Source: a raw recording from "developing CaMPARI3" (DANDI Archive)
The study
CaMPARI is a fluorescent calcium sensor that violet light converts permanently from green to red while calcium is high; it also dims reversibly when it binds calcium. To develop CaMPARI3, the authors expressed CaMPARI1 and candidate variants in mice with viral vectors and compared them by two-photon imaging of visual cortex.

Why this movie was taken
It is one of many recordings made to compare variants. Living mouse phpV18-1 (P60) expresses CaMPARI1 variant 18 after retro-orbital injection of a PHP.N-capsid virus. Imaging was at 950 nm, 160 µm deep by the recording's name, during visual stimulation of unstored type and timing. Left: fluorescence, darker when calcium rises. Right: same area, fall below each pixel's 85th percentile in noise units, white for more dimming. The clip covers 0 to 59.6 s, 150 frames of 12 averaged raw frames (0.4 s each), smoothed in space and time; a 172x172 px crop enlarged 2-fold, scale not recorded. Crop and excerpt were chosen using the authors' traces, not at random. Motion and bleaching are uncorrected; movement, bleaching, stray light or vessel shadows can also appear on the right, and faint flickering mottle is noise.

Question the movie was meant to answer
Does this variant's fluorescence change in cortical cells during the recording, and if so where and when?

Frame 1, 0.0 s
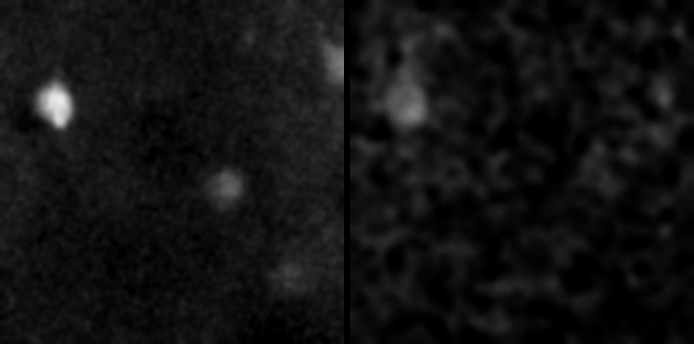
These are a few cells in the visual cortex of a living mouse that make CaMPARI1 variant 18, probably layer 2/3 neurons at this depth. When such neurons fire, voltage-gated channels admit calcium, which pumps, exchangers and buffers then clear over roughly a second or more. Calcium bound to the sensor's calmodulin domain dims the green fluorophore, so activity appears as a reversible loss of light; permanent conversion would also need violet light, which is not mentioned here. The recording asks whether this dimming is large enough to follow activity in vivo.

One cell is far brighter than the other three or so, as expected if viral dose and expression differ between cells, though resting calcium and focal depth also contribute. The sparse labelling leaves most neighbours unseen. The bright cell already sits moderately below its own upper baseline, across its body and a tapering extension that looks like a proximal dendrite, so its calcium may be somewhat raised. The dimmer cells show no dimming clearly above noise. A single frame cannot separate calcium from a small tissue shift or slow drift; a whole-cell drop followed by recovery, without displacement, would favour calcium.

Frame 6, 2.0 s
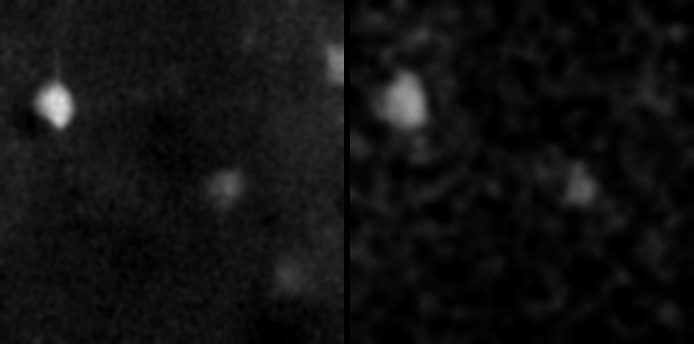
The brightest neuron's sensor loses more light across the cell body over the first 0.8 to 1.2 s, then holds near that level to 2.0 s without recovering. A mid-field neuron dims across its body from about 0.4 s and stands clear of the tissue by 0.8 s, while the other labelled cells change no more than the tissue around them. Calcium entering during a burst of spikes could produce this, with continued firing or slow calcium clearance and sensor release sustaining it, and shared visual drive could recruit both cells.

The dendrite follows a different course. Its dimming exceeds that of the flanking tissue until about 1.2 s, then falls to the tissue's level by 2.0 s, so it reappears as a thin process while the soma stays dim. Thin dendrites can clear calcium faster than the soma because they have more membrane for their volume. A small depth shift could also sharpen the process, but nothing moves sideways measurably and the tissue beside it has not yet recovered. Both somata now dim more than any patch of unlabelled tissue, which favours firing, although only a recovery would show that the change is reversible.

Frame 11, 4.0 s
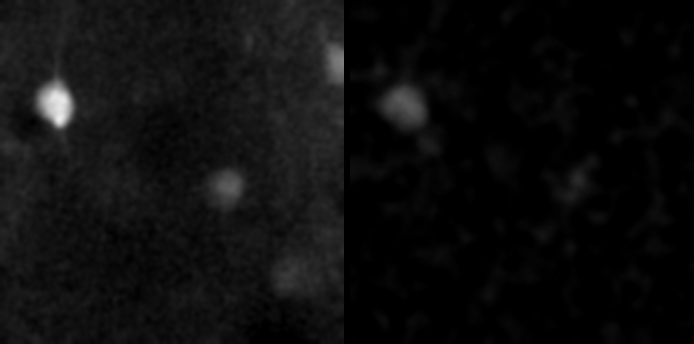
The two dimmed neurons are regaining fluorescence, which fits calcium being pumped out and released from the sensor after a bout of firing. The mid-field neuron turns first, brightening slowly from about 2.0 s, and by 4.0 s it has won back less than half of its loss. The brightest neuron holds its dimming until about 3.2 s, then regains about a third of its loss by 4.0 s. If this is calcium, the brighter cell probably fired longer.

The tissue between the cells leads both of them: it brightens from about 1.6 to 2.0 s and is more than halfway back by 4.0 s. This tissue is neuropil, a mesh of fine axons and dendrites, some of which carry the sensor, so its recovery may be falling calcium in many processes at once. Added stray light fits poorly, because the dark vessel shadows brighten far less than the tissue. Changing blood absorption remains possible, since even calcium-insensitive GFP dims in visual cortex during gratings [PMC12119086]. The brightest soma stayed dim while the tissue recovered around it, so its signal is at least partly its own.

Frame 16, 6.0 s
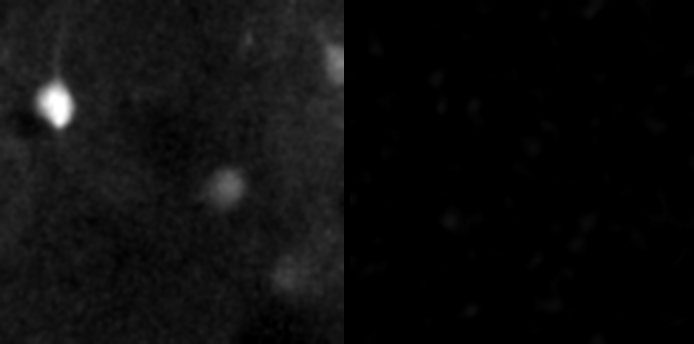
The brightest neuron finishes its recovery, probably as calcium leaves the cytosol and the sensor's calmodulin domain releases what it had bound. Its soma brightens gradually, with the dimming about halved by 4.8 s, only a trace left at 5.6 s and none above noise at 6.0 s. Counted from about 3.2 s, the return takes some 2.4 s, compatible with calcium extrusion and slow sensor unbinding after firing stops, although tapering firing would look similar. The mid-field neuron keeps a faint dimmed patch until about 4.8 s, then also reaches its upper baseline.

A whole-soma return without sideways displacement strengthens the calcium reading, as does its outlasting most of the background's recovery. It is not decisive: residual dimming across the tissue fades too, and fine processes, including the bright cell's dendrite, become somewhat clearer, so a slow depth shift may contribute. At 6.0 s no labelled cell shows evidence of raised calcium.

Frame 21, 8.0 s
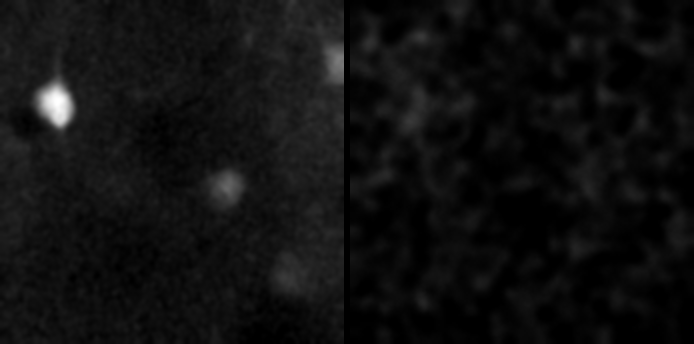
The labelled neurons stay quiet for most of this interval: from 6.0 to about 7.2 s every soma sits at or near its upper baseline, so the brightest neuron's recovery holds and its calcium has probably returned to rest. Neither it nor the mid-field neuron moves sideways or changes shape clearly.

From about 7.4 s the whole tissue loses light quickly, and diffuse dimming spreads through regions with no labelled soma by 8.0 s. The loss is largest where the tissue is brightest and small in the vessel shadows, so it is not simply the removal of stray light. Sensor in the neuropil, the mesh of fine axons and dendrites, is a reasonable source: in mouse visual cortex neuropil responds to gratings more reliably than nearby cell bodies [PMC5519560]. A change in blood absorption or depth could still contribute. By 8.0 s the brightest and mid-field somata have each lost about 6 to 7% of their light against some 4% for the tissue, probably the start of renewed calcium entry, though neither yet stands out clearly from the mottle.

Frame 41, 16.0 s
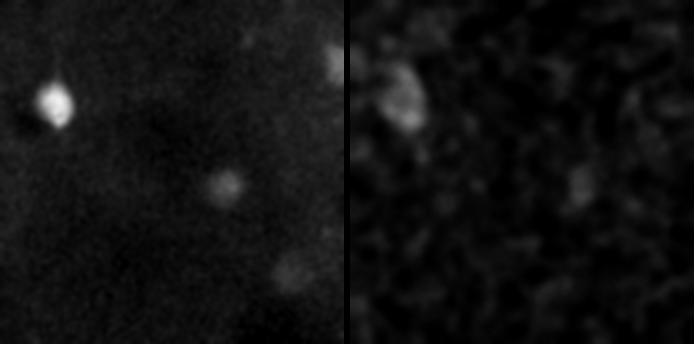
The two responsive neurons probably fire a second bout and recover, and both begin a third. By 9.2 s the brightest and mid-field somata dim well beyond any patch of tissue. The tissue turns first, at 8.8 s, and is nearly half recovered by 10.8 s, yet both cells remain dimmed in compact, soma-sized patches, which suits lingering calcium or slow release from the sensor. The cells are about halfway back at 12.0 s and show only traces at 13.2 s.

At 14.0 to 14.8 s cells and tissue alike sit at their upper baselines, so calcium has probably returned to rest in somata and neuropil. By 16.0 s the tissue has dimmed again from about 15.2 s, the brightest soma has followed it and the mid-field cell dims as well. Recurrence roughly every 8 s suggests a repeating visual stimulus driving both, though its timing is unknown. A related CaMPARI1 study in this cortex alternated 4 s of gratings with 4 or 8 s of grey [PMC9871923]. The brightest cell's uneven dimming, stronger along one edge, could include early neuropil dimming mixed in at its margin. The other labelled cells show no clear response.

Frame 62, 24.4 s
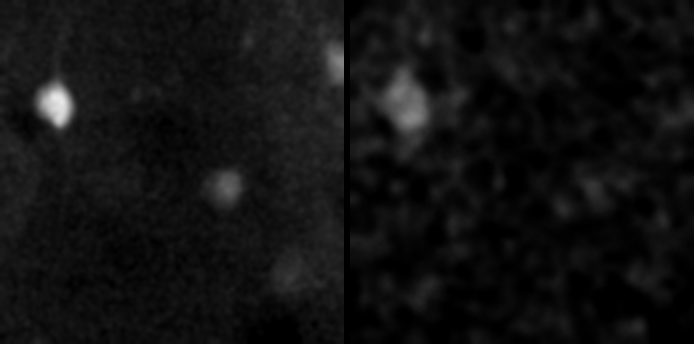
The brightest and mid-field neurons complete the third bout, with the clearest evidence yet of calcium entering and then clearing. Between 16.0 and 17.6 s their sensor dimming deepens sharply while the surrounding mottle barely changes, and the brightest cell's uneven patch fills its whole soma. At its deepest, 17.2 s, this soma has lost about a quarter of its recorded light, against some 5% for the tissue. This favours firing over a tissue shift. Both somata remain strongly dimmed at 18.8 s as the background fades. By 20.0 s both are only about halfway back, more than a second behind the tissue, consistent with calcium extrusion and slow sensor release.

By 22.4 s the brightest soma is close to its upper baseline, with the mid-field cell back by 23.2 s, so both have probably cleared their calcium. From about 23.6 s diffuse dimming returns across the tissue, and by 24.4 s the brightest soma dims beyond it, probably starting a fourth bout. The mid-field cell does not yet stand out. The roughly 8 s recurrence strengthens the guess of a repeating stimulus, and the tissue's lead over the soma suggests that neuropil is engaged first. The other labelled cells show no clear response.

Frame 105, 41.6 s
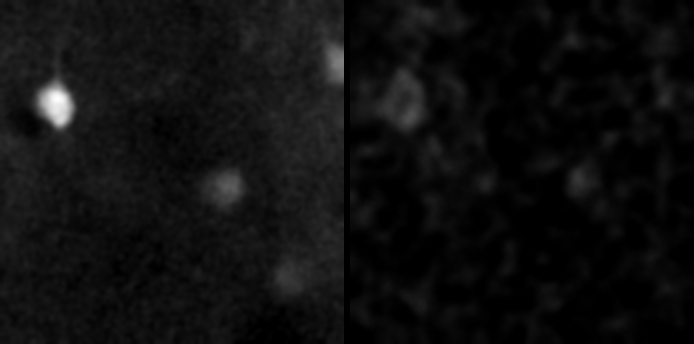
The brightest and mid-field neurons complete two more bouts of probable calcium entry, and a third, weaker one is under way. In the fourth bout the brightest soma is dimmest at 25.6 s; the mid-field cell reaches its own peak nearly a second later, at 26.4 s, and both are largely recovered by 28.8 s. In the fifth bout both dim strongly at 33.2 to 33.6 s and stay dimmed in compact patches at 34.4 s although much of the surrounding mottle has faded, as expected if calcium lingers after firing. They are about halfway back at 35.6 s and sit at their upper baselines from 36.8 to 38.8 s.

Diffuse tissue dimming returns from about 39.6 s, and both somata follow. The brightest neuron loses only about 11% of its light by 41.2 s, against 21% and 16% in the two bouts before, and its dimming looks ring-shaped; the mid-field cell loses about 10%. Both still just exceed the strongest tissue patch, so weaker firing is likely, perhaps to a less preferred stimulus. The ring may reflect early neuropil dimming mixed in at the soma's margin or calcium reaching the nucleus late. The other labelled cells show no clear response.

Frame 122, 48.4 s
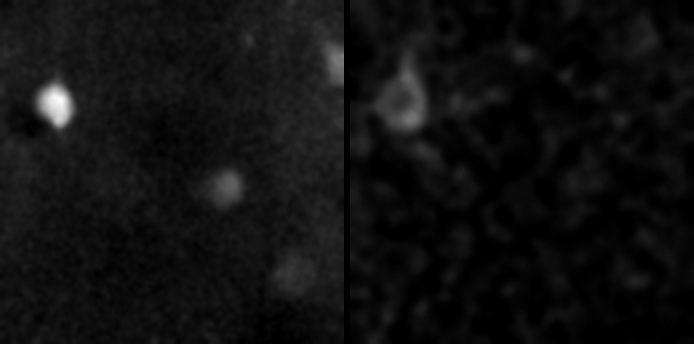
The brightest neuron probably begins another bout of calcium entry at 48.4 s, after several seconds without detectable activity. The weak episode near 41 s ended much as the stronger bouts did: the tissue is halfway back at about 42.0 s and the brightest soma nearly a second later, and the mid-field cell stays slightly dim until about 44.0 s. Somatic signals that outlast the tissue favour weak firing in both. From 44.8 to 47.2 s no cell dims above noise, as expected once calcium has been cleared.

Tissue dimming returns from about 47.6 s, and at 48.4 s the brightest soma and its proximal dendrite dim together beyond it. The dendrite falls about half a second ahead of the soma, and its loss of light makes it fade from view. Synaptic drive or spikes spreading back into thin processes could raise calcium there first. The somatic dimming is still strongest at its edges, which could come from neuropil mixed in at the margin, a lag around the nucleus, or a slight depth shift, although nothing moves sideways. The mid-field neuron has begun to dim but does not yet stand clear of the tissue, and the other labelled cells show no clear response. The roughly 8 s rhythm persists.

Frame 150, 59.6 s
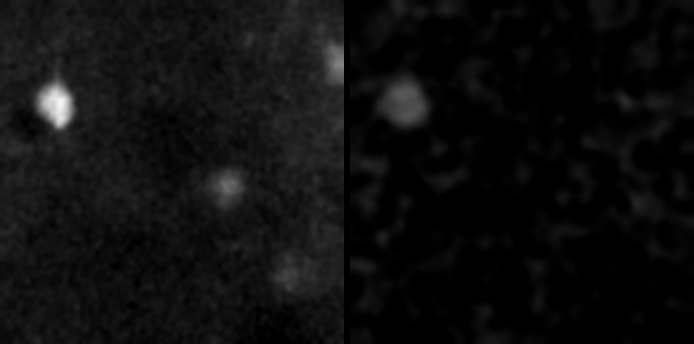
The brightest neuron completes the bout that began at 48.4 s and starts another, so this variant reports repeated activity in this cell to the end. Its sensor dims strongly across the whole soma from 50.0 to 51.2 s, by about a quarter of its recorded light, while the surrounding mottle stays weak. The dimming then falls to a trace by 53.6 s and is gone at 54.4 s, as expected when calcium is extruded and released from the sensor. The mid-field neuron joins this bout weakly, standing clear of the tissue from 49.6 to 51.2 s, and has recovered by about 52.0 s, ahead of the brightest cell.

At 56.8 s a ring again appears in the brightest soma, and it fills by 57.6 s. Calcium-bound sensor may rise last around the nucleus, but earlier neuropil dimming at the soma's margin could look the same. The peak is weaker than in the previous bout, and only about a quarter of the loss is regained by 59.6 s, so calcium clearance or tapering firing is still incomplete. In this last bout the mid-field neuron dims no more than patches of tissue do. The two cells share their timing in most bouts, but not their response strength.

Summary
Calcium enters a firing neuron through voltage-gated channels and dims the calmodulin-based sensor reversibly. Extrusion, buffering and sensor unbinding then restore the light. The brightest of about four labelled cortical neurons dims and recovers on an 8 s rhythm. Its episodes begin at or before 0 s, then near 8, 16, 24, 32, 40, 48 and 56 s. The soma loses about 26% of its recorded light in the strongest, at 17.2 and 50.8 s, 15 to 21% in most others and about 11% near 41 s. Recovery takes some 2 to 4 s, and the last is incomplete at 59.6 s. A mid-field neuron dims in the same bouts up to 48 s, most near 9 to 11 and 16 to 19 s, weakly near 41 and 50 s, and not separably from the tissue in the last. The tissue between the cells dims by about 5% on the same rhythm, starting 0.4 to 0.8 s before the brightest soma and usually recovering about a second before it. This is probably neuropil, the mesh of fine axons and dendrites, responding to the same drive: in mouse visual cortex neuropil follows gratings more reliably than nearby cell bodies [PMC5519560]. Stray light fits poorly, since vessel shadows change little; blood absorption could contribute, because GFP too dims there during gratings [PMC12119086]. A repeating visual stimulus is the likely driver, and 8 s would fit the 4 s grating and 4 s grey of a related CaMPARI1 study [PMC9871923], but the timing here is unknown.

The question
Fluorescence clearly changes in the brightest neuron, throughout its soma and in all eight cycles, and in the mid-field neuron in seven of them. The best evidence for calcium is compact somatic dimming that exceeds or outlasts that of the tissue, at 17.2 to 20.0, 25.6, 34.4 and 50 to 53 s in the brightest cell and at 10.8, 18.0, 26.4 and 34.4 s in the mid-field one. No sideways movement accompanies it. The other two labelled cells dim no more than tissue does; one of them is brighter than the mid-field cell yet loses only 2 to 6%, so a common change in excitation or gain is unlikely. Their weak signal does not prove silence. Another recording from the same mouse shows a similar tissue rhythm, with cells that respond in some cycles only. Depth shifts, blood absorption and a missing stimulus record still prevent full attribution to calcium. Because dimming is in noise units and the crop was selected, the movie cannot rank this variant's sensitivity.

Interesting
1. The brightest neuron's response strength may repeat every four bouts: the strongest, near 17 and 50 s, are four apart, and the weakest of each set come near 8 and 40 s. If eight grating directions ran in order, as a related study's design would allow [PMC9871923], opposite directions would lie four apart and an orientation-tuned cell would do this. Confidence is low, with only two cycles. Test with stimulus timestamps and many randomised repeats.

2. In that neuron the proximal dendrite and soma margin tend to dim before the soma's centre, and the dendrite usually recovers before the soma. Calcium changes faster in thin processes and could reach the nucleus late, but early neuropil dimming mixed in at the margin, or a depth shift, could look alike. Test with faster volumetric imaging, a calcium-insensitive structural marker and a nuclear label.

3. The mid-field neuron shares most bouts but with different relative strength: its response near 50 s is modest when the brightest cell's is maximal. It may prefer different stimuli or adapt. Confidence is moderate that the cells differ. Test with repeated trials, neuropil correction and simultaneous electrophysiology.

